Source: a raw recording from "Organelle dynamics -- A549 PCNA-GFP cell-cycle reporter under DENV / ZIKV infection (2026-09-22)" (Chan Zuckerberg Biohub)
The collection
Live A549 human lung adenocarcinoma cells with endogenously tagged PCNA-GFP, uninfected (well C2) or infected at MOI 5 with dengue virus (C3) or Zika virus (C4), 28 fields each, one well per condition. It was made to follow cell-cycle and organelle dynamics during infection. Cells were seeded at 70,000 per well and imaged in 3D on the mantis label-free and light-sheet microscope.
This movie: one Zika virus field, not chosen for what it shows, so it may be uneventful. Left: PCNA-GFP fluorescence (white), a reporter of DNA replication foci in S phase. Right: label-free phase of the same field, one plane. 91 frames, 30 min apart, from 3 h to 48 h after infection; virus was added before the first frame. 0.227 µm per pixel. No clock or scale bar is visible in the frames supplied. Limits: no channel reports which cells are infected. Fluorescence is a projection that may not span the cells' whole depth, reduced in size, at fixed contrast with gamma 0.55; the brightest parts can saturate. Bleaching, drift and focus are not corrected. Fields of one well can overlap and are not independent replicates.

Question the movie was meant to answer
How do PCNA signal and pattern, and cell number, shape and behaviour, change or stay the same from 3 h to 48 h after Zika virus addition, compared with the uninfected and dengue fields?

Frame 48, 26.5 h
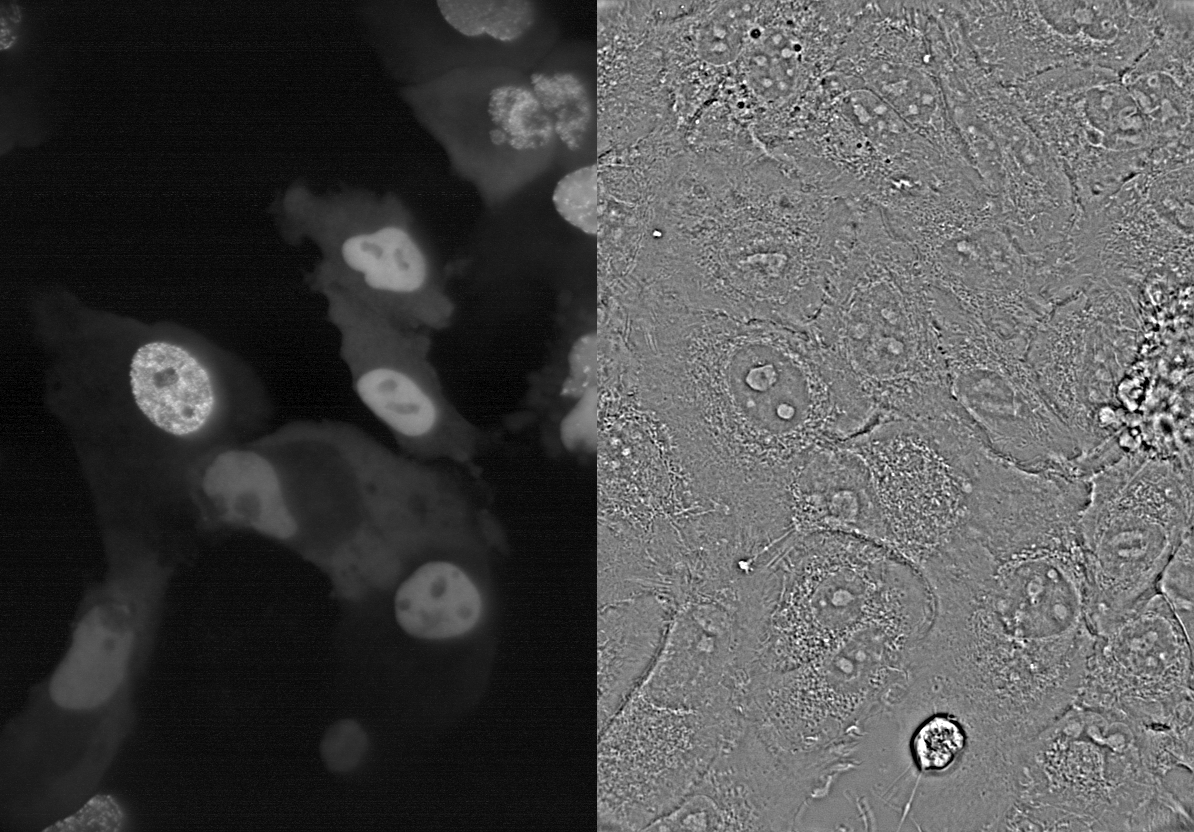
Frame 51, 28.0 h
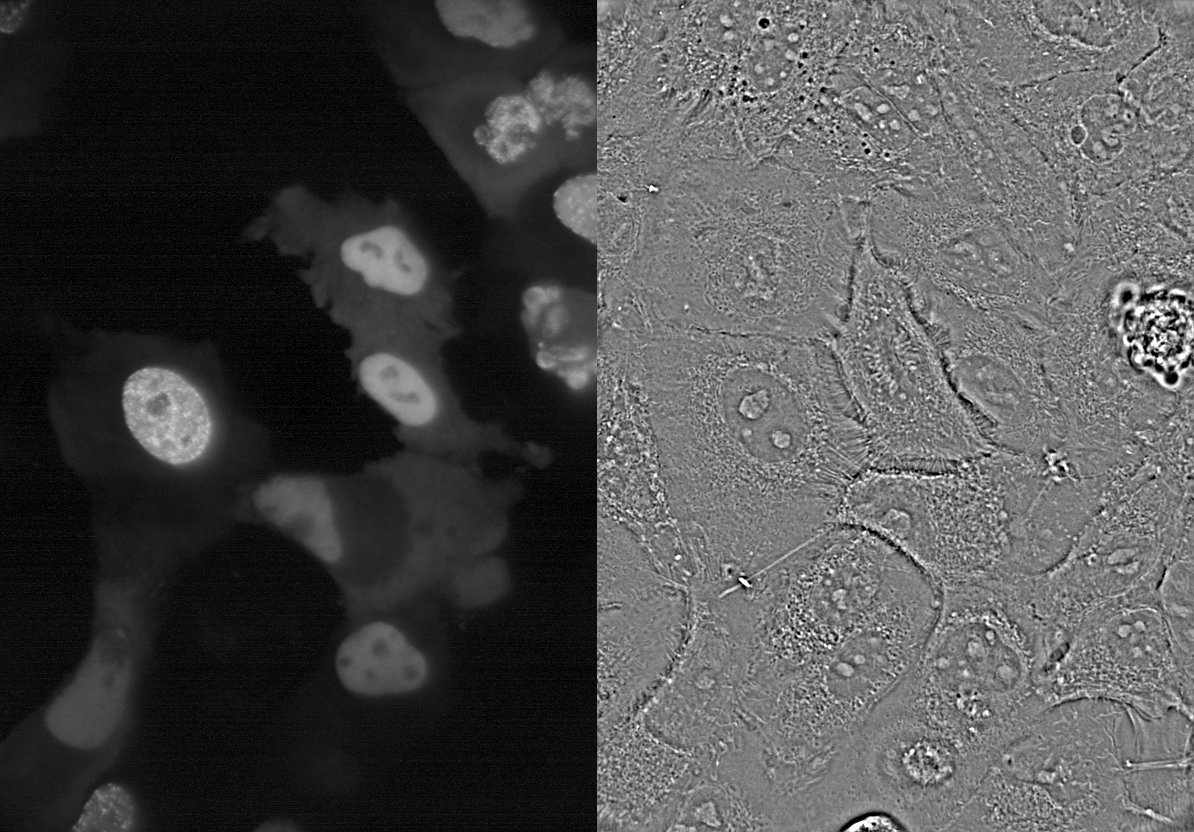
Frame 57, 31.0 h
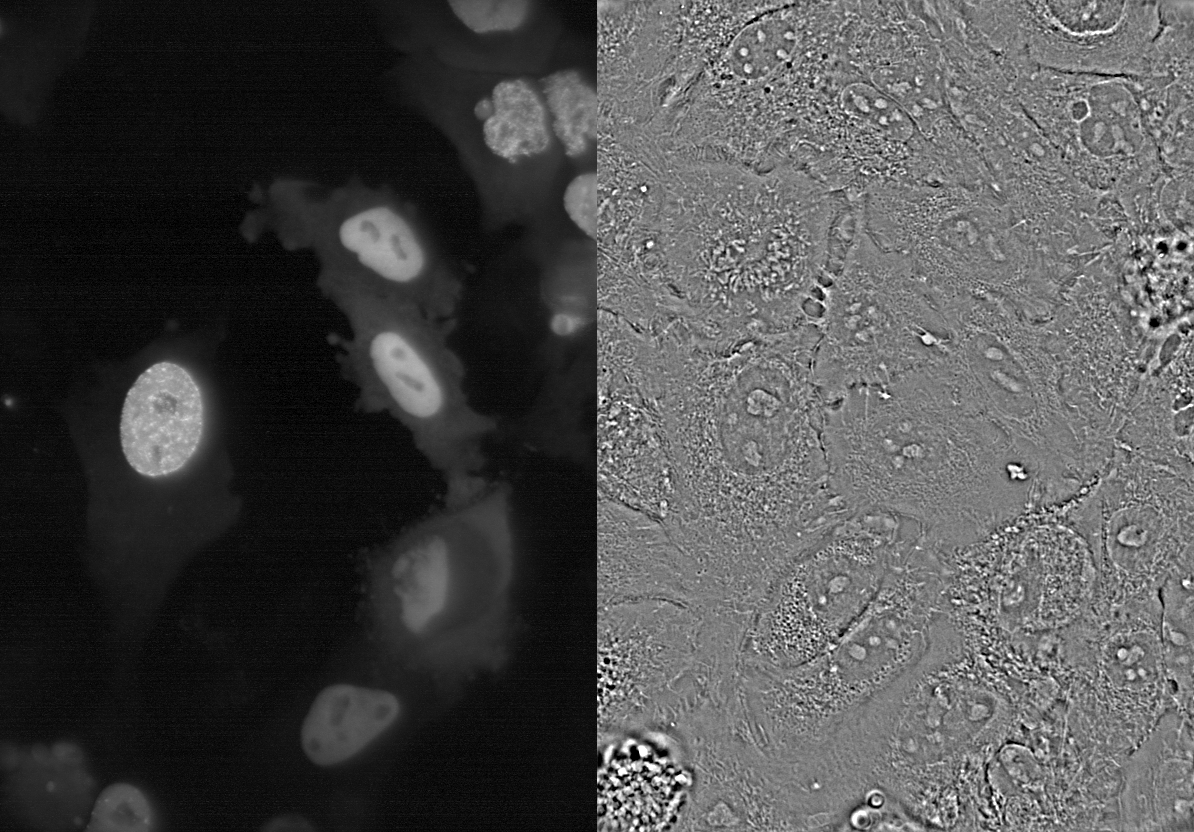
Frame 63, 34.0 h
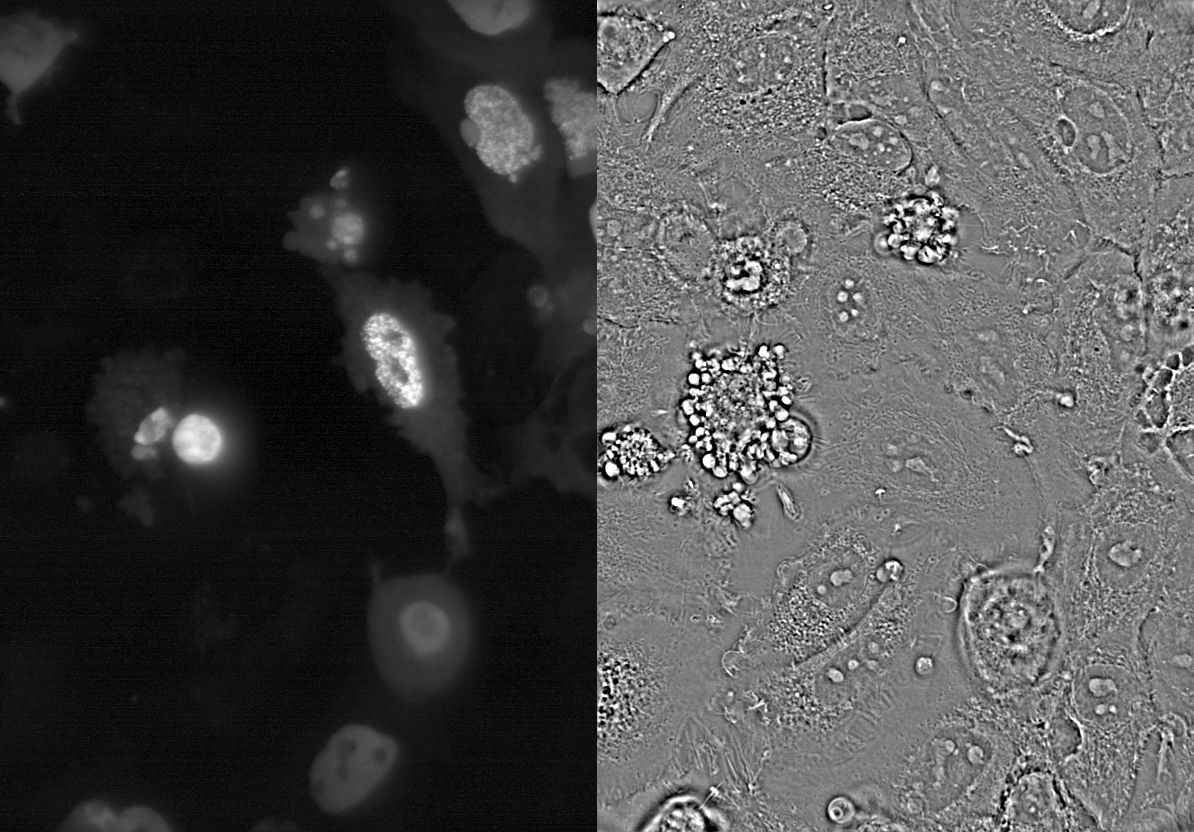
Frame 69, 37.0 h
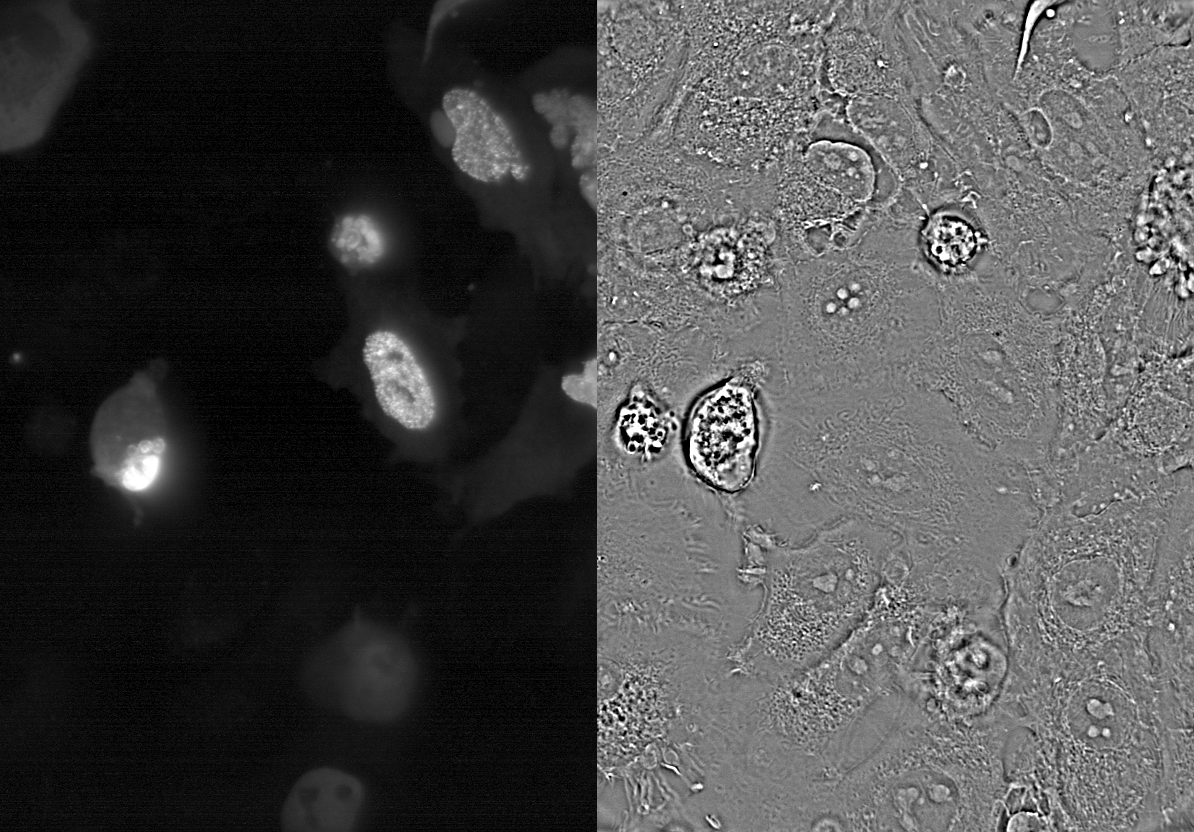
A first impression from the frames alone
Replication foci fade without a coarse late-S stage just before sudden death. Seen: from 28 to 33.5 h the nucleus enlarges, its nucleolar shadows shrink and foci give way to nearly smooth PCNA with small dots. One frame later it is a condensed body with fragments. Other nuclei here pass through large late foci. Inference: forks may have shut down or clamps unloaded before late domains were copied, so death may follow replication failure. A short late stage between frames is less likely but possible.

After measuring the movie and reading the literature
DNA-copying spots fade early before cell death
In a Zika-exposed culture, one cell began copying its DNA, but the spots that mark copying faded over about six hours without the usual last stage of large bright spots, and the cell then died within half an hour.

What cannot be tested comes first: no DNA synthesis, DNA content, damage, infection or z-stack data are available, so cause and mechanism stay open.

PCNA forms foci that change through S phase: fine early foci, a dimmer mid-S pattern, then large bright late foci that vanish abruptly. In six movies, 26 of 28 trackable S exits (13 Zika, 9 uninfected, 4 dengue) passed through that coarse stage, which lasted a median of about 2.8 h and never less than two frames. Tracking loses edge and touching nuclei, so this is a sample, not a census.

The focal Zika-well nucleus is one of the two exceptions. It enters S at 21.5-22 h and settles at foci contrast near 0.10. From 27.5 h contrast falls to 0.056 at 33.5 h, interrupted by a rebound to 0.092 at 31.5 h, while the nucleus grows 1.64-fold and total PCNA signal rises about 2.6-fold. Label therefore moves into a diffuse pool. At 34.0 h the cell is blebbing with a condensed, fragmented nucleus. Edge sharpness did not change, which argues against blur. Some contrast could still be lost because the projection may not span a swelling nucleus.

The observation is confirmed for this nucleus. That its S phase did not reach the late stage is likely (about 80%). That it had stalled, and was not merely slow and then cut short, is only about 55%. Three measurements speak against it: a completing uninfected nucleus dips to 0.070, not far above 0.056; another uninfected nucleus stands at 0.10 at the same 11.5 h after entry and is unfinished at 17.5 h; and the fade includes a rebound. Shrinking nucleolar shadows are normal mid S.

That death followed from replication failure is not supported. A neighbour with flat pre-S PCNA died within about an hour of it, and another nucleus in the field stayed in fine foci for 15 h without dying. A shared upstream stress fits equally well.

The other exception is a dengue nucleus that lost its foci after about 4.5 h of S, stayed smooth for about 4.5 h, then died. None of 9 uninfected exits did so, but 1 of 15 Zika and 1 of 5 dengue exits against 0 of 9 is no evidence of a virus effect.

No paper accompanies the record. The nearest opened work shows loss of mid and late PCNA patterns under low hydroxyurea. What is left as new is seeing something similar in two flavivirus-exposed cells before death; my 7 searches found no such report. The useful next step is the fate of every S entry per well, from the archive's tracks, with EdU and DNA content.

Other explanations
1. Slow or deep but normal mid S, interrupted by an unrelated death: about 30%. For: uninfected track 26 and Zika track 15 are also at 0.10-0.12 at 11.5 h; uninfected track 70 dips to 0.070. Against: the late, continuing decline to 0.056 that no tracked completer shows.
2. Projection, thickness or swelling hides foci: about 10%. The projection may not span the nucleus, and more out-of-plane diffuse signal lowers relative contrast; phase softened at f58-62. Against: constant edge sharpness, crisp residual dots. Z-planes were not available, so not excluded.
3. Coarse stage missed between frames: about 3%. Shortest seen was 2 frames at contrast >0.14.
4. Replication completed with an atypical pattern: not excluded without DNA content; residual dots and absent nucleolar shadows argue against.
5. Repeat round in a large 4N cell: speculative; pre-S area 5377 px resembles post-S nuclei (about 5000-5500), but 2D area is not ploidy.

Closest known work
Nearest: PMC3447815 (opened). Live endogenous PCNA in HeLa; low-dose hydroxyurea abolishes mid and late foci patterns and S takes at least twice as long. Same: no late pattern. Differs: drug, no virus, cells eventually finish S. Left as new: only that a similar loss is seen, in single nuclei, in flavivirus-exposed A549 cells shortly before death.
PMC11765805 (opened): hydroxyurea removes PCNA from foci within minutes. Same: foci lost. Differs: speed, drug, no virus.
PMC7619400 (opened): without checkpoint, PCNA/RFC are depleted, S does not finish, cells die. Differs: drugs, no virus.
PMC9093132 (opened): Zika in neural progenitors gives DNA damage and mitotic catastrophe without Chk1/Chk2 activation. Differs: cell type, death through mitosis; no live PCNA imaging seen in the passages read.
PMC10653888 (abstract only): stress-response signalling peaks at 24 h in dengue and Zika infection; no replication foci.

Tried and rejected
Disfavoured by test: defocus, bleaching, saturation, missed coarse stage. Rejected: Zika-specificity (dengue case; Zika completer). Withdrawn from my first draft: that uninfected S lasts 12-14 h and that all nuclei with observed entry exceed 0.13 by 11.5 h (uninfected track 26 and Zika track 15 do not), and that the focal value lies far below completer minima (0.056 versus 0.070). Automatically flagged tracks 10 and 104 were rejected on viewing. Edge-cut Zika track 8 kept small dots for hours but did reach coarse foci. The first segmentation returned no results and was replaced. No census of deaths by cell-cycle stage.

